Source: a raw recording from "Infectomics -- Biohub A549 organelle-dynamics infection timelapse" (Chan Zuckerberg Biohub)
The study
Live A549 human lung adenocarcinoma cells carrying fluorescent reporters are imaged in 3D over time on Mantis, a combined label-free and light-sheet microscope. With this marker, the archive holds 45 dengue fields (five wells) and 9 uninfected control fields (one well). Fields of one well can overlap, so they are not independent replicates.

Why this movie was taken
It is one field of this collection, not chosen for what it shows. Dengue virus was added at MOI 5. Left panel: fluorescence, green = SEC61B (endoplasmic reticulum), magenta = pAL40 (viral infection reporter). The record does not explain how pAL40 works; from general knowledge, such flavivirus sensors are anchored in the endoplasmic reticulum and move into the nucleus once cut by the viral protease. Right panel: label-free phase of the same field, one plane. 67 frames, 30 min apart, 3 to 36 h after infection (taking the archive's hours post perturbation as the first frame); 0.227 µm per pixel. Fluorescence is a projection that may not span the full cell depth, shown with gamma 0.7 and fixed contrast; bright parts can saturate. Bleaching, drift and focus are uncorrected.

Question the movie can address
Do reporter distribution, endoplasmic reticulum and cell shape change over time after dengue virus is added, and if so when and in which cells?

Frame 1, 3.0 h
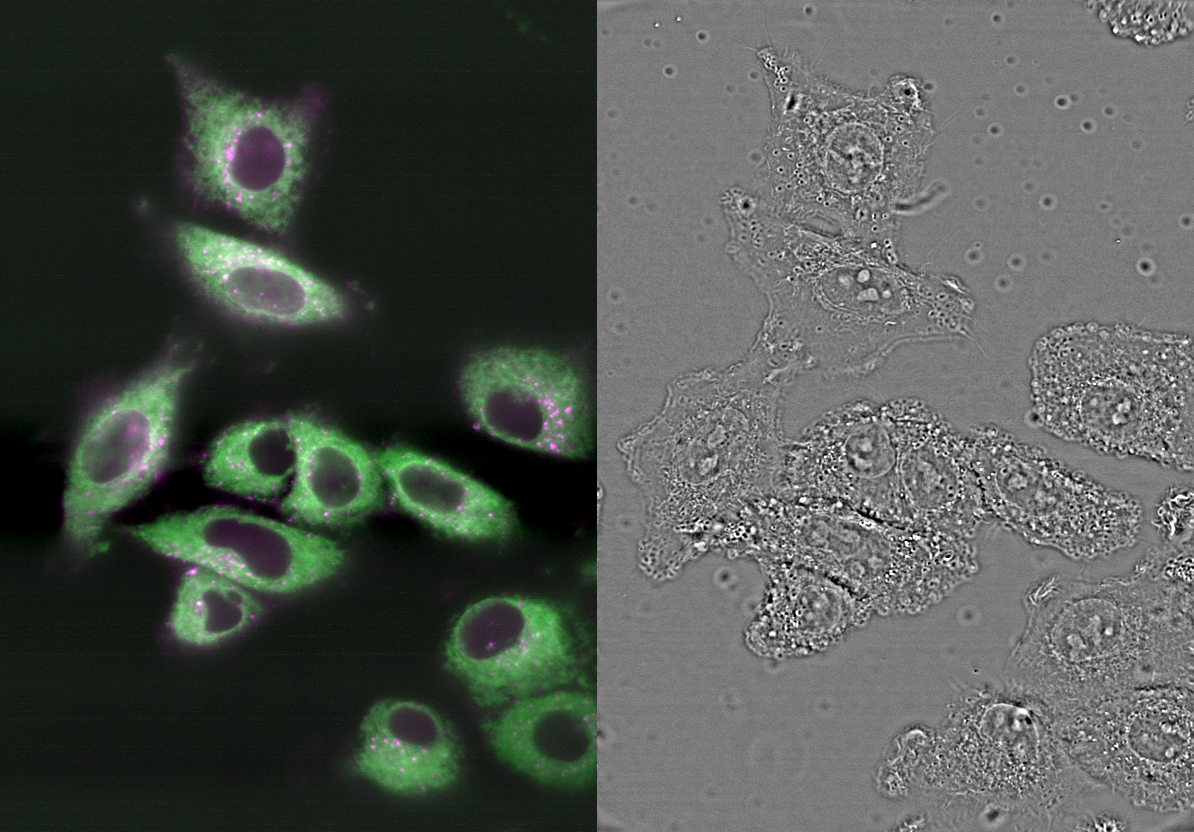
These A549 cells carry a reporter on SEC61B, a subunit of the channel through which new proteins enter the endoplasmic reticulum. Dengue virus depends on this organelle: in other work, its RNA is translated there into one polyprotein, the viral NS2B-NS3 protease helps cut it up, and ER membrane is folded into replication sites. If pAL40 works like similar sensors, that protease should release it from the ER to enter the nucleus, so the movie can ask when, and in which cells, viral protease becomes active and whether ER and cell shape change with it.

At 3 h the cells look healthy. SEC61B fills the cytoplasm as a fine, continuous network and rims smooth oval nuclei, with no large ER clump beside them. In phase, the cells are spread, several with thin lamellae, and their nucleoli are distinct. pAL40 lies mostly outside the nucleus, as haze and as puncta that may be endosomes, lysosomes or reporter aggregates. Nuclei are generally darker than the cytoplasm, but a few, notably in the elongated upper cell, hold faint signal, which could be uncut background or light from above and below in the projection. Nothing here yet demonstrates infection; incoming genomes have probably had little time to make protease.

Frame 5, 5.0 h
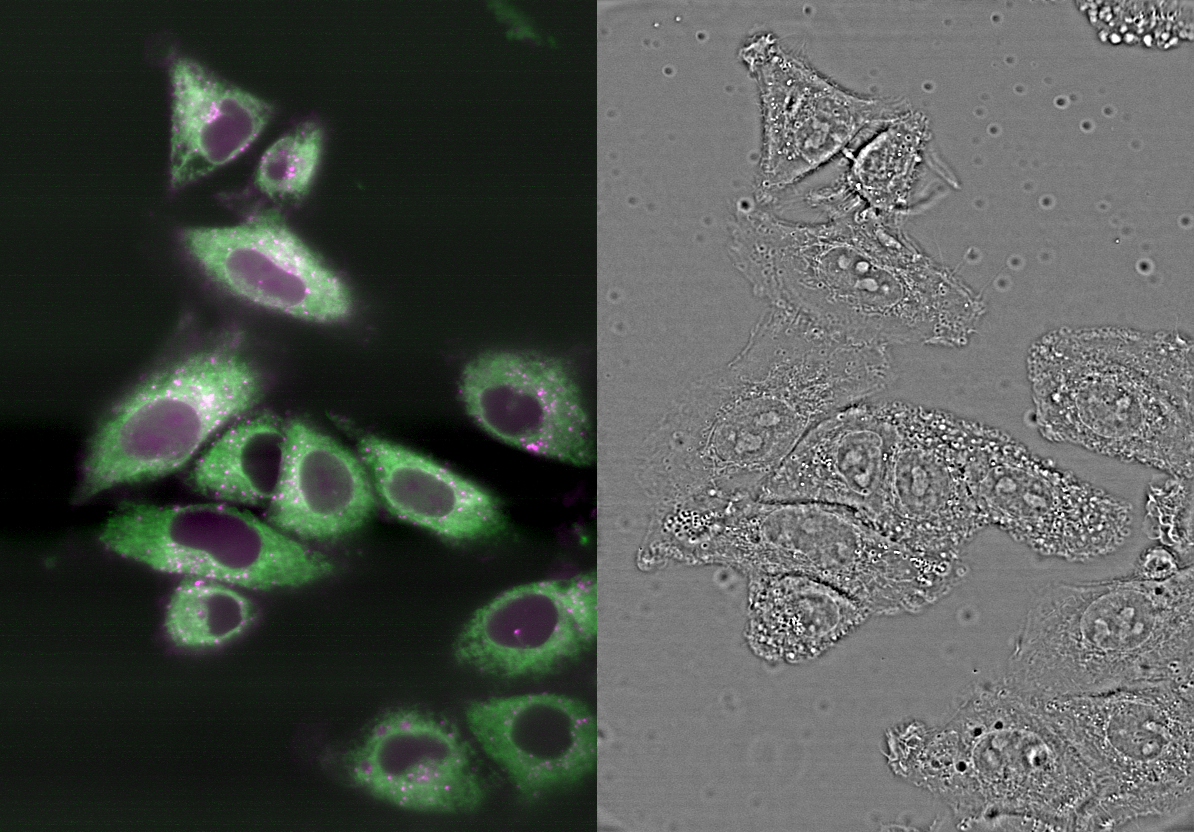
The uppermost cell divides, so the host's cycle is still running 5 h after virus was added. By 4.0 h it has retracted to a compact block held by thin fibres, its nucleoli and smooth nuclear rim are gone, and SEC61B forms coarse strands around an irregular clear area, probably the condensed chromosomes. Two daughters are present at 4.5 h, and by 5.0 h SEC61B again outlines a nucleus in each. One daughter is respreading while the other remains small and compact, so their unequal size may partly reflect spreading. Both inherit ER and pAL40 puncta, which gather near the nuclei.

Division complicates the infection readout: open mitosis removes the nuclear barrier, so pAL40 haze in a daughter nucleus need not mean cleavage. The elongated upper cell and its left-hand neighbour keep their faint nuclear signal, perhaps slightly clearer, without a decisive shift. Elsewhere the ER stays finely spread, with no sign of viral remodelling.

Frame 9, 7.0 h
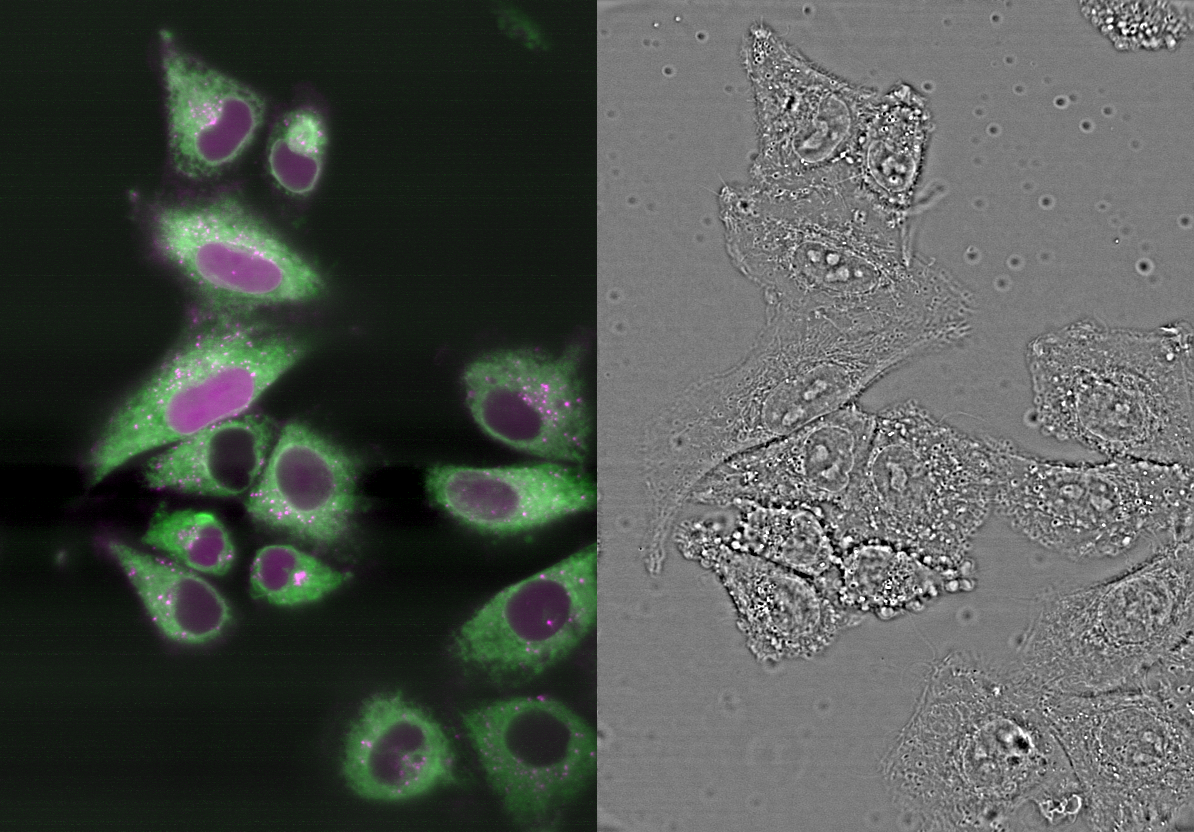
PAL40 now shifts into the nucleus in the elongated upper cell and its left-hand neighbour, the first convincing candidates for viral protease activity. Their nuclear signal climbs steadily from about 5 h, faster in the left-hand neighbour, where it nearly triples between 4.5 and 7.0 h and outshines its surroundings while the perinuclear pAL40 haze fades. That exchange favours release from the ER and import over a general rise in expression. Neither cell divided, so mitotic mixing cannot explain it, and nuclei in two uninfected fields do not fill over these hours, which argues against slow leakage. Onset is early, however: a similar ER-anchored sensor in U2OS cells began to move about 8 h after dengue infection [PMC9640912]. The faint signal noted at 3 h may have been background or an early start. Both cells keep a finely spread ER, distinct nucleoli and spread bodies, so the reporter responds before any visible remodelling.

A second cell divides in the lower cluster: flat at 6.0 h, it is rounded with bright ER clumps at 6.5 h and two compact daughters at 7.0 h. Their nuclear pAL40 is ambiguous for the reason given earlier. Most other nuclei stay dim, so the response is uneven between cells.

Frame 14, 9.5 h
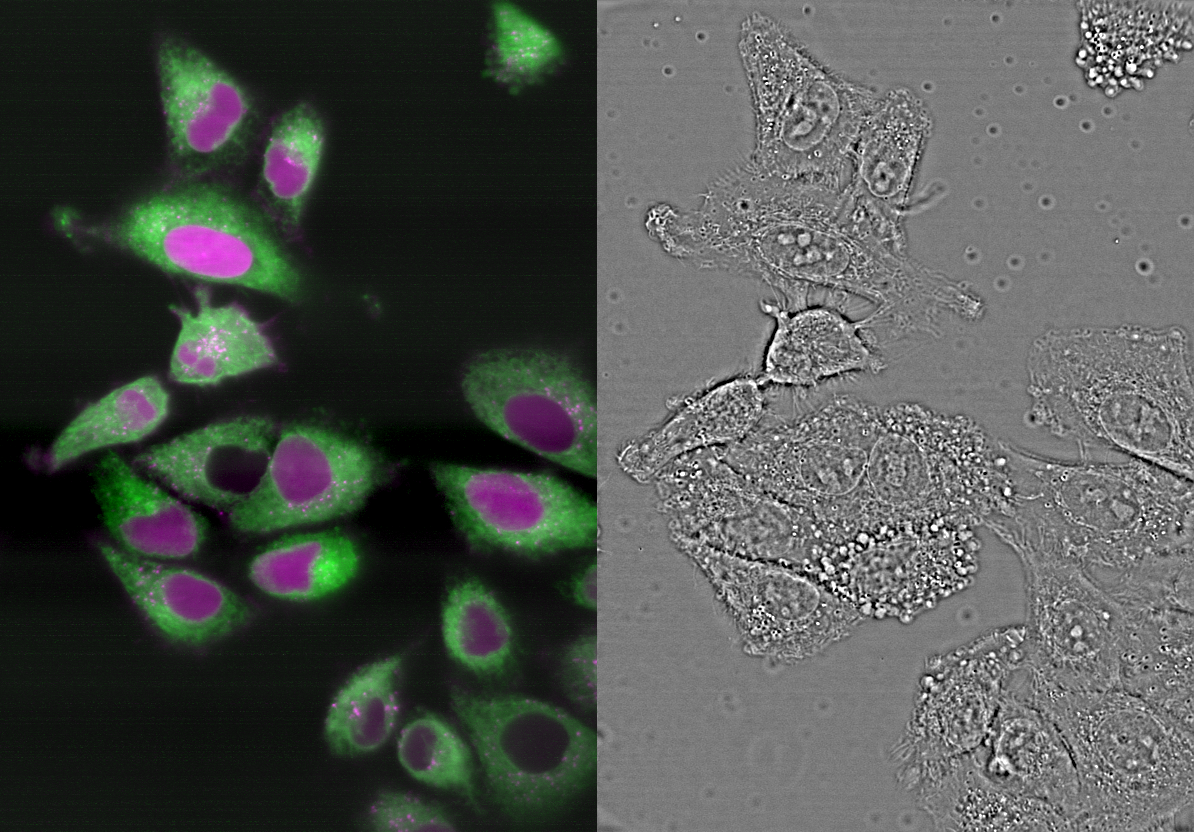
Nuclear pAL40 spreads through the group, so probable viral protease activity is no longer confined to two cells. The elongated upper cell becomes the brightest. Undivided cells follow from about 8.5 h, notably the right member of the central pair and the tapered cell beyond it, where mitotic mixing cannot explain the rise. Their spread bodies and fine ER change little. The left member of the pair stays dark beside its brightening partner: it may be uninfected, delayed or poor in reporter.

The left-hand neighbour then divides despite its strong reporter signal. At 9.0 h its nuclear pAL40 spills into the cytoplasm while SEC61B strands cross a clear, probably chromosomal, area, so the nuclear pool was largely soluble; by 9.5 h two compact daughters hold dim nuclei. This drop reflects envelope breakdown, not lost protease activity.

Two lower cells also divide. Earlier daughters keep ER massed beside indented nuclei, which may be post-mitotic packing rather than viral remodelling.

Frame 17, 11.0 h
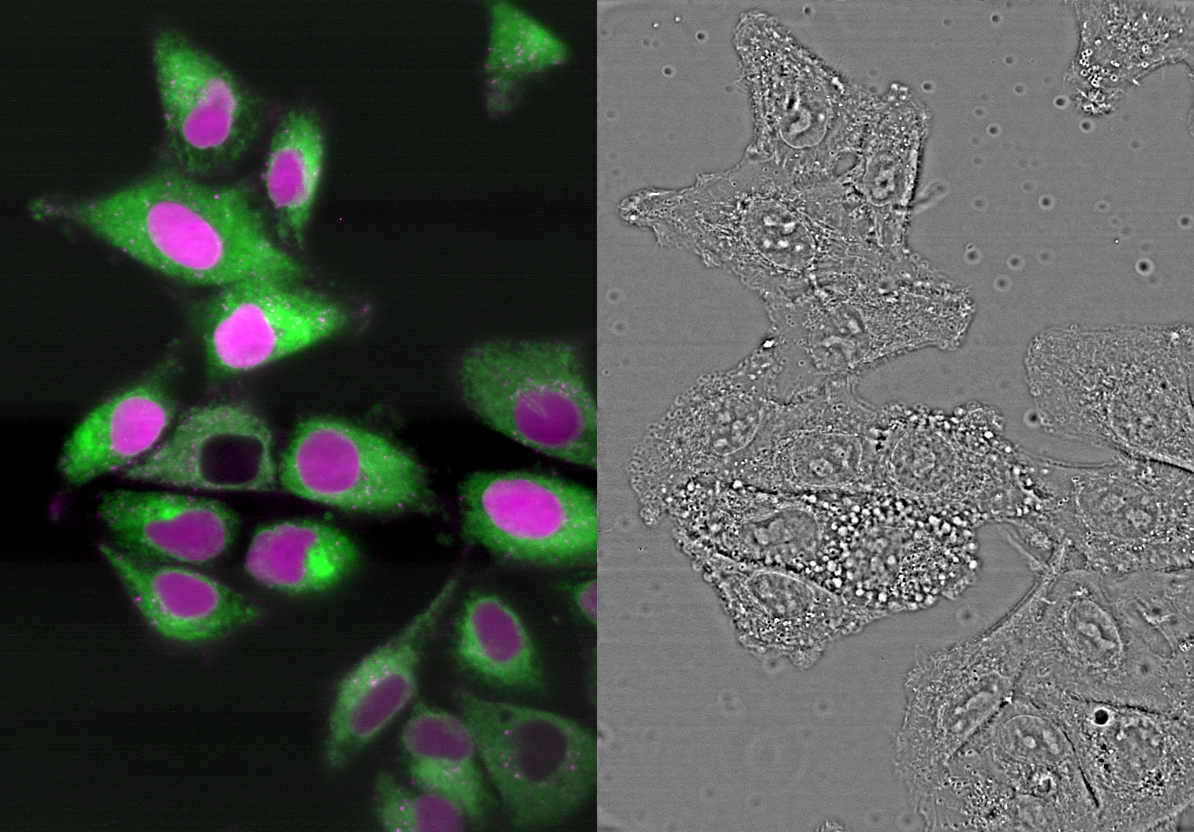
The two daughters of the left-hand neighbour refill their nuclei with pAL40 within half an hour: dim at 9.5 h, bright by 10.0 h and holding since. Rebuilt envelopes have probably re-imported the reporter already cut in the mother, supporting the earlier reading that the drop reflected envelope breakdown. Both daughters respread, and the right one packs dense SEC61B beside its nucleus from 10.0 h.

In undivided cells the shift continues. The tapered cell brightens strongly, and the right member of the central pair loses cytoplasmic haze, leaving SEC61B cleaner around its filled nucleus. Its dark partner keeps pAL40 haze and puncta outside the nucleus, which makes lack of reporter less likely than no infection or delayed protease activity.

Below the pair, one daughter of the 7.0 h division has kept SEC61B massed in its nuclear indentation since it formed, and the mass grows denser by 11.0 h instead of dispersing as the cell respreads. Post-mitotic packing can explain its start but less easily its growth, so early viral ER remodelling is plausible. Refractile beads around its margin are no evidence of infection, since uninfected cells carry them too.

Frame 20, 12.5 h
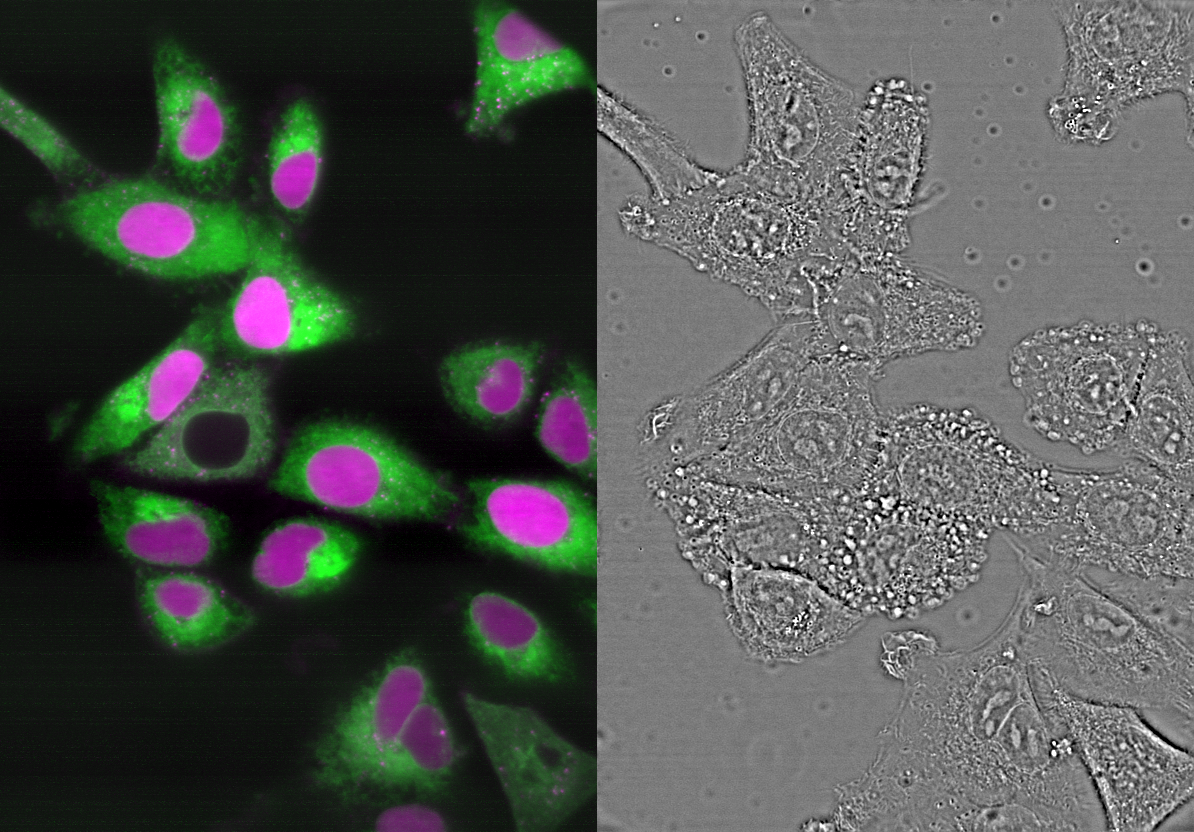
The cell above the tapered cell divides while already carrying nuclear pAL40. At 11.5 h it rounds up, its pAL40 disperses and SEC61B surrounds an irregular clear area, probably chromosomes. By 12.0 h two daughters hold the reporter in rebuilt nuclei, repeating the release and re-import seen before. Because the mother was already positive, mitotic mixing alone does not explain their signal. Both respread with beaded, probably blebbing, margins.

In the lower cluster, the two daughters of the 9.5 h division come back together: the boundary seen between them in phase at 11.0 h is gone by 11.5 h, their nuclei abut and SEC61B appears continuous around both. Regression of an incomplete cytokinesis, leaving one binucleate cell, fits this better than chance contact between neighbours, although close overlap could look similar. A cell beside them, its nucleus still nearly empty of pAL40, loses its smooth nuclear outline and retracts at 12.5 h, probably entering mitosis.

The dark member of the central pair still excludes pAL40, with fine ER, beside strongly positive neighbours. SEC61B remains massed in the indented nucleus below the pair and beside the nucleus of the strongly positive cell above it, and a similar patch builds in that cell's elongated sister. Persistence makes ER reorganisation plausible, but does not show that virus causes it.

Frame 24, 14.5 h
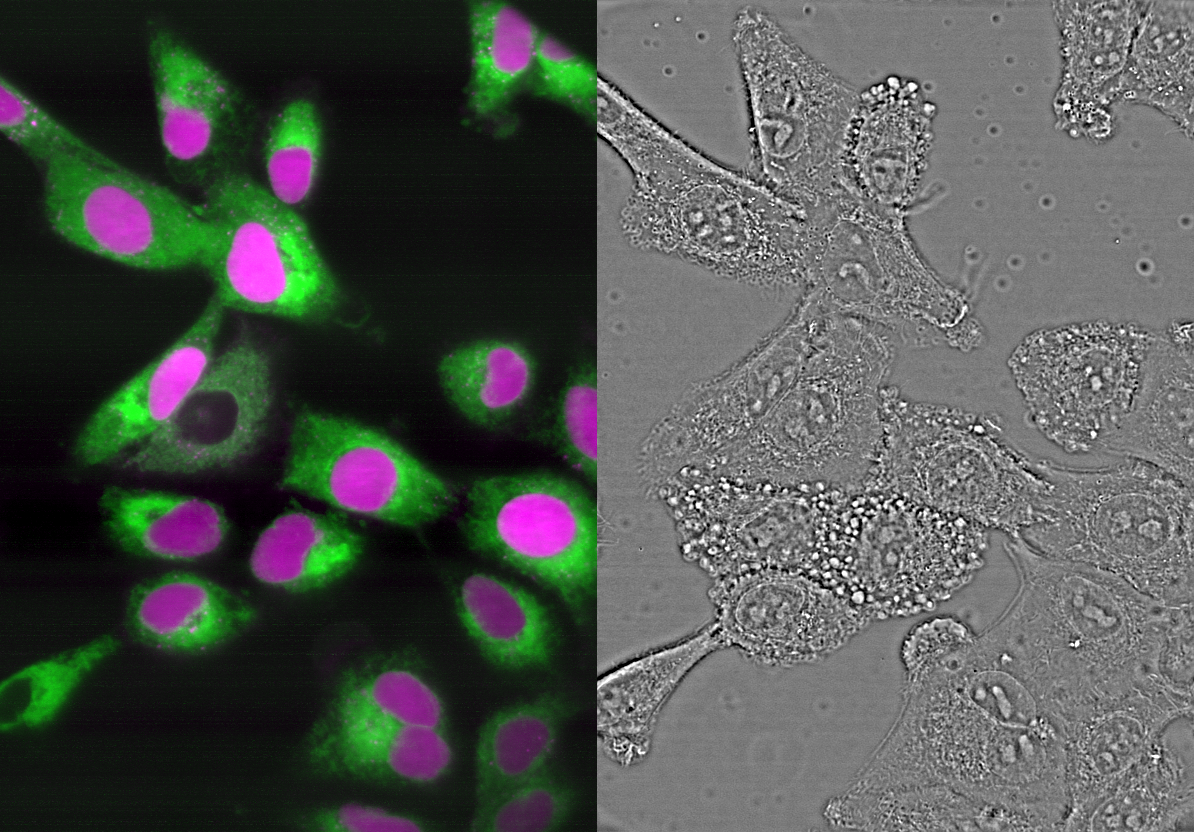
Division continues in infection-reporter-positive cells, and two lineages refill their nuclei differently. The upper-right cell, already positive, rounds up with dispersed pAL40 at 13.5 h and has daughters by 14.0 h; the visible nucleus of one is bright by 14.5 h, again consistent with re-import of a pre-cleaved pool. The lower cell that retracted at 12.5 h was indeed in mitosis: its compact daughters at 13.0 h start with little nuclear pAL40 and gain it gradually as they respread by 14.5 h. Since their mother was nearly negative, this slower rise may reflect new cleavage, although uncut reporter trapped at mitosis or post-mitotic import cannot be excluded.

The dark member of the central pair still largely excludes pAL40, and a cell crawling in at lower left also has a dark nucleus, so the response remains uneven. SEC61B stays massed beside the nucleus of the strongly positive cell above the pair even as that cell moves and changes shape, making simple crowding less likely there.

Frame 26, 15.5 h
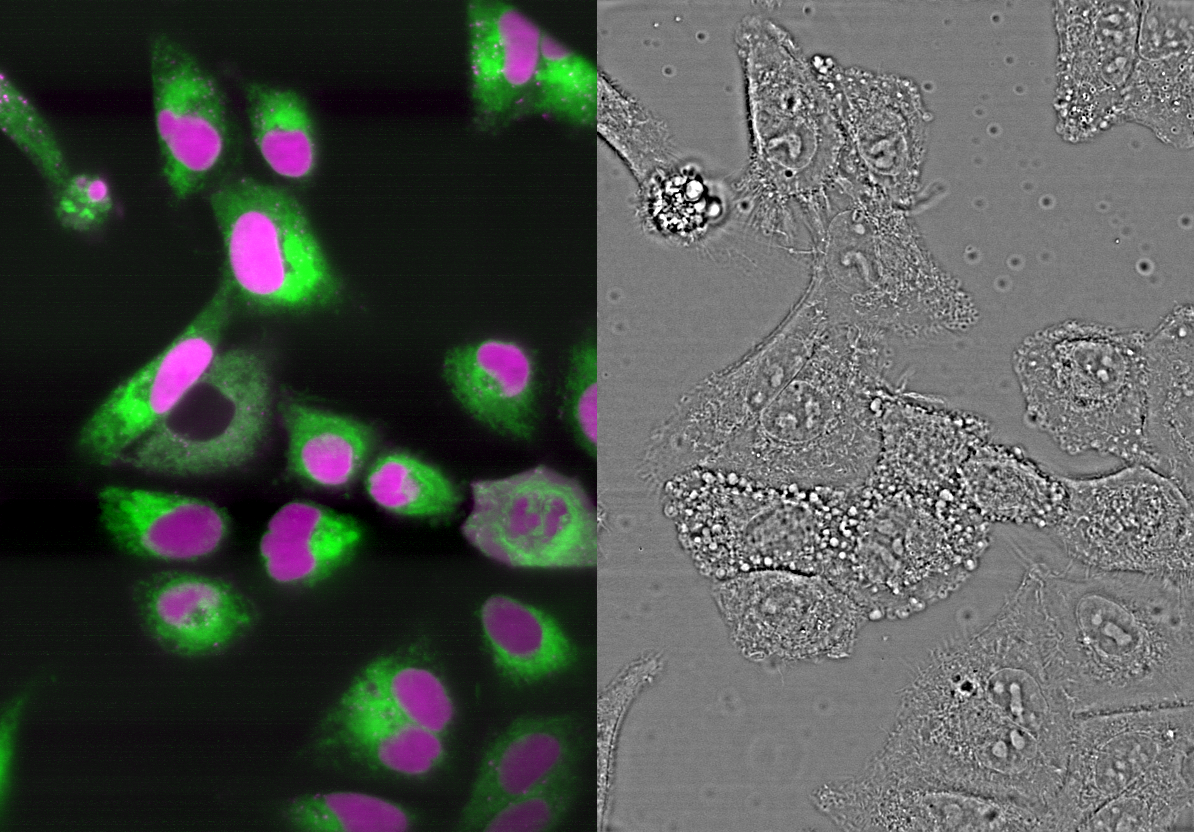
The first clear cell death takes the elongated upper cell, one of the two that filled with pAL40 first, next to the strongly positive cell with the dense ER mass. Its nuclear reporter had already fallen by about a quarter between 10.5 and 14.5 h while that neighbour's stayed high. Flat at 14.5 h, it shrinks and pulls away on retraction fibres by 15.0 h. By 15.5 h it is a small refractile ball with clumped SEC61B and a compact pAL40 body, possibly a nuclear fragment. This fast collapse resembles apoptosis. Early onset followed by early death fits a viral cause, but light stress or spontaneous death cannot be excluded from one cell, and brighter neighbours stay spread, so current reporter brightness does not predict imminent death.

Other positive cells still divide. A central cell rounds up in mitosis at 15.0 h, SEC61B strands surrounding a chromosome-like plate, and by 15.5 h its two daughters have pAL40-filled nuclei. The large positive cell to the right has meanwhile released its nuclear pool, with chromosome-like clear lobes, and is also in mitosis.

The dark cell still excludes pAL40 and keeps fine ER.

